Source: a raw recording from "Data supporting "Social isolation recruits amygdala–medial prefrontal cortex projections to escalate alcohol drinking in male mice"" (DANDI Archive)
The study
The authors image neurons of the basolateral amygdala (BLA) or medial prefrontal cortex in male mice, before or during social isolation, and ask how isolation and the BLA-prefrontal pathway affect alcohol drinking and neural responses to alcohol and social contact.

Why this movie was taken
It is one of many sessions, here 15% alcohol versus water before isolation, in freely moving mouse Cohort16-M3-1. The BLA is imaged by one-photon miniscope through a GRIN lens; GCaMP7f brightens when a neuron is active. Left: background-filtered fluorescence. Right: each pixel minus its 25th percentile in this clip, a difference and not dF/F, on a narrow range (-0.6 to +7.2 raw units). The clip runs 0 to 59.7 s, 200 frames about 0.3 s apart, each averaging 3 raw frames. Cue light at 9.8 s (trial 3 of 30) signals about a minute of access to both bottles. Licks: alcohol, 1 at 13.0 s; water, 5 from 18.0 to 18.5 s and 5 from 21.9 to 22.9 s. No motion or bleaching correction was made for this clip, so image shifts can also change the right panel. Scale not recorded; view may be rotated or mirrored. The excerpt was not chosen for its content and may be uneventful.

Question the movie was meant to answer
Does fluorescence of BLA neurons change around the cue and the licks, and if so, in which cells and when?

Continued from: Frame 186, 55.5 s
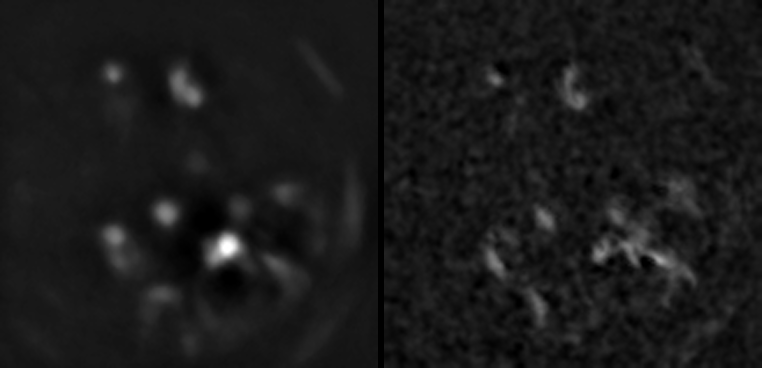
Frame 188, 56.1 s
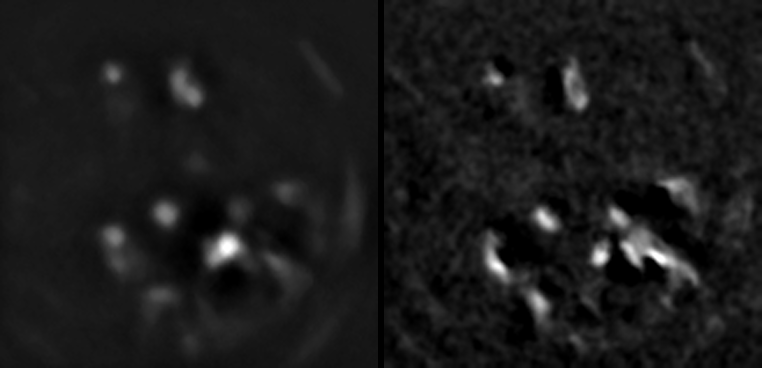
The BLA neurons still show no clear calcium transient; the tissue ends a pause of about 0.9 s near its usual position and is then displaced again. At 55.8 s the faint edge signals are only slightly more compact. By 56.1 s they are strong beside deep dark flanks around the brightest neuron and its neighbors, while cell bodies keep nearly the same brightness. GCaMP7f can rise this fast, but calcium entry would not darken one side of each cell this deeply, so a quick head or brain movement is likelier.

The faint patches left over several cells at 55.5 s intensify in place and gain dark partners, which supports residual displacement over weak activity. The isolated cell and the nearby cell pair brighten on different sides, and the brightest neuron gains two flanking patches as its core dims slightly. Simple sliding would not produce this, so tissue deformation, a focus change or smear within the averaged frames probably contributes. The round neuron's patch is compact, but it strengthens with the field-wide shift.

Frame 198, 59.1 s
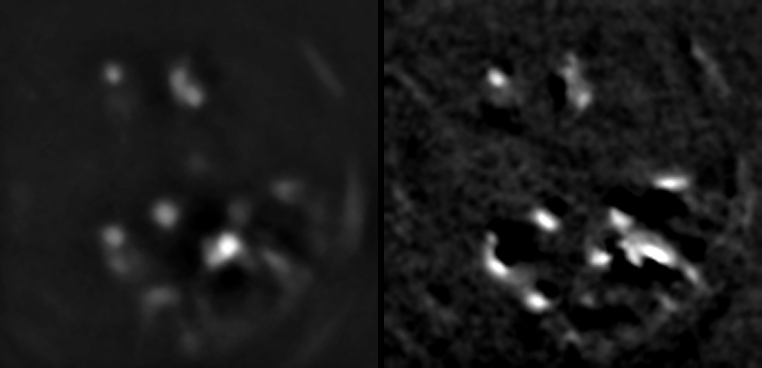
The BLA neurons still show no clear calcium transient; the tissue moves a little further after 56.1 s and then stays displaced, slightly unsteadily, for at least 2.4 s. By 59.1 s it has reached its furthest position in this direction, nearly a mirror image of the edge pattern at the start. The shifts since then have therefore added up to a slow drift, with quick swings on top, of about a tenth of a cell's width for the round neuron. By 56.7 s the cell near the lens rim has exchanged its broad patch for a narrow upper-edge streak, and dark areas have deepened below several cells. Most cell bodies keep nearly the same brightness while this pattern persists, so another held head posture or a change of focus is likelier than sustained synchronous firing.

The isolated cell loses its dark upper edge and by 59.1 s carries a compact signal over its body, its brightest state here and about 14% above 55.8 s. Taken alone this looks like activity, but the small cell beside the brightest neuron dims meanwhile, a dark zone opens below the isolated cell, and its brightness has followed the field-wide shift throughout, so displacement or focus explains it better.

Near the clip's end, no neuron shows a clear cue or lick response, although movement could have masked weak ones.

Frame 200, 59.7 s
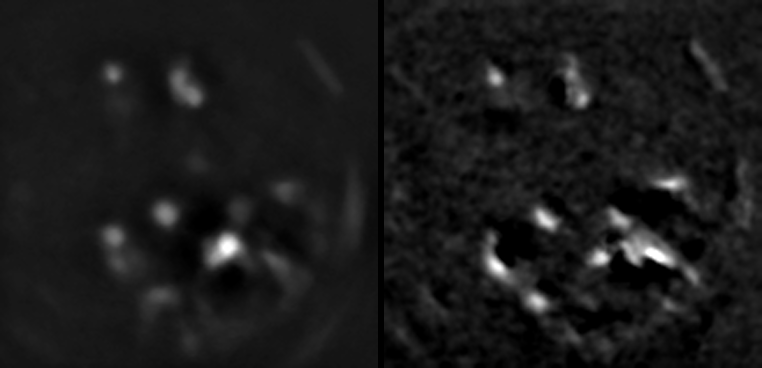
The BLA neurons still show no clear calcium transient as the clip ends; the tissue stays displaced and eases only slightly. Bright edges dim modestly across most cells from 59.1 to 59.7 s, while their deep dark flanks narrow a little but persist and most cell bodies keep nearly the same brightness. This partial, shared easing fits small movement within a held posture better than many neurons' calcium falling at once.

The isolated cell's compact signal shrinks and dims with the others, weakening its case as a responder.

Over the whole minute, no neuron shows a convincing response to the cue, the alcohol lick or either water bout. The tissue does not come back to where it began: cell edges end with the opposite polarity to the start, so brightness before and after the licks is compared across a drifting view. Once that shared drift is allowed for, a whole-cell brightening of about 10% would probably have stood out in the better-resolved cells. Smaller or briefer firing could be hidden, and one trial cannot establish that these cells are unresponsive; motion-corrected traces across trials would be needed.

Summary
BLA neurons integrate sensory input and learned value, in other work largely as glutamatergic projection cells restrained by local inhibition. Spiking admits calcium and brightens GCaMP7f throughout the cell body. About ten cell-sized sources were visible here, and none gave a clear transient; most kept nearly the same brightness for the whole minute. The changes were mainly mechanical or optical: bright edges paired with dark flanks appeared and collapsed together across cells, as expected if the tissue or focal plane shifted, perhaps with head or brain movement. Most of this was one slow drift that ended nearly opposite to where it began, with quick swings of 0.3 to about 1 s on top. The tissue started displaced (0.0 s), moved abruptly just before the cue (8.4-8.7 s), shifted around the cue and alcohol lick, and moved again at 17.7 s, before the first water bout. Smaller back-and-forth shifts followed through the bouts. Larger ones came at 32.7-33.9, 34.8-35.1, 38.1, 39.3 and 41.1 s, with brief swings back toward the starting side at 31.8, 36.3 and 40.5 s. The tissue was steadier until about 48 s, then displaced from 51.0 to 54.6 s and, furthest of all, from 56.1 s to the end.

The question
I saw no convincing fluorescence response to the cue, the alcohol lick or either water bout in any cell, so I cannot name a responder or a response time. The movie answers only partly. After allowing for the shared shift, no measurable cell body stepped by more than about 3% at any event, and a whole-cell rise of about 10% lasting a second would probably have stood out in the better-resolved cells. These are changes in filtered brightness, not dF/F, and the brightest neuron's core is clipped in the fluorescence view. Weak or brief responses remain possible. The isolated cell is the main trap: it brightens by nearly 10% after the alcohol lick and again around the first water bout. The second rise begins before the first lick, both follow the edge signals of all the other cells, and a small neighbor of the brightest neuron dims in mirror image, so displacement or focus explains them better. For comparison, cells in another BLA recording from this dataset brighten across the whole body without a deep dark flank. Motion-corrected traces across all 30 trials are needed.

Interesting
1. The tissue drifts in one main direction rather than visiting separate postures. Edge patterns at 38.1 and 59.7 s match closely, and both are nearly the reverse of 0.0 s. Over the minute the round neuron moves by roughly a tenth of a cell's width. I am confident of the drift, but its cause (settling brain, head posture, focus) is a guess. Registering the whole session and comparing shifts with head-tracking video would test it.

2. Displacement is uneven. From start to end, cells on opposite sides of the field move in opposite directions, so no single slide fits, and the isolated cell brightens by about a quarter while the small cell by the brightest neuron dims by a similar amount. Tissue may deform or tilt, or focus may change, beneath the lens. Confidence is moderate, because overlapping light and the background filter's dark surround distort cells near the brightest neuron. Comparing rigid with nonrigid registration would help.

3. The brightest neuron stays bright without a clear transient. High indicator expression, better focus, raised resting calcium or steady firing could explain this. Its flanks vary by only a few percent and its core never rises more than about 2% above its own baseline, but the cause is unknown. Whole-session traces, histology and simultaneous electrophysiology could separate these.

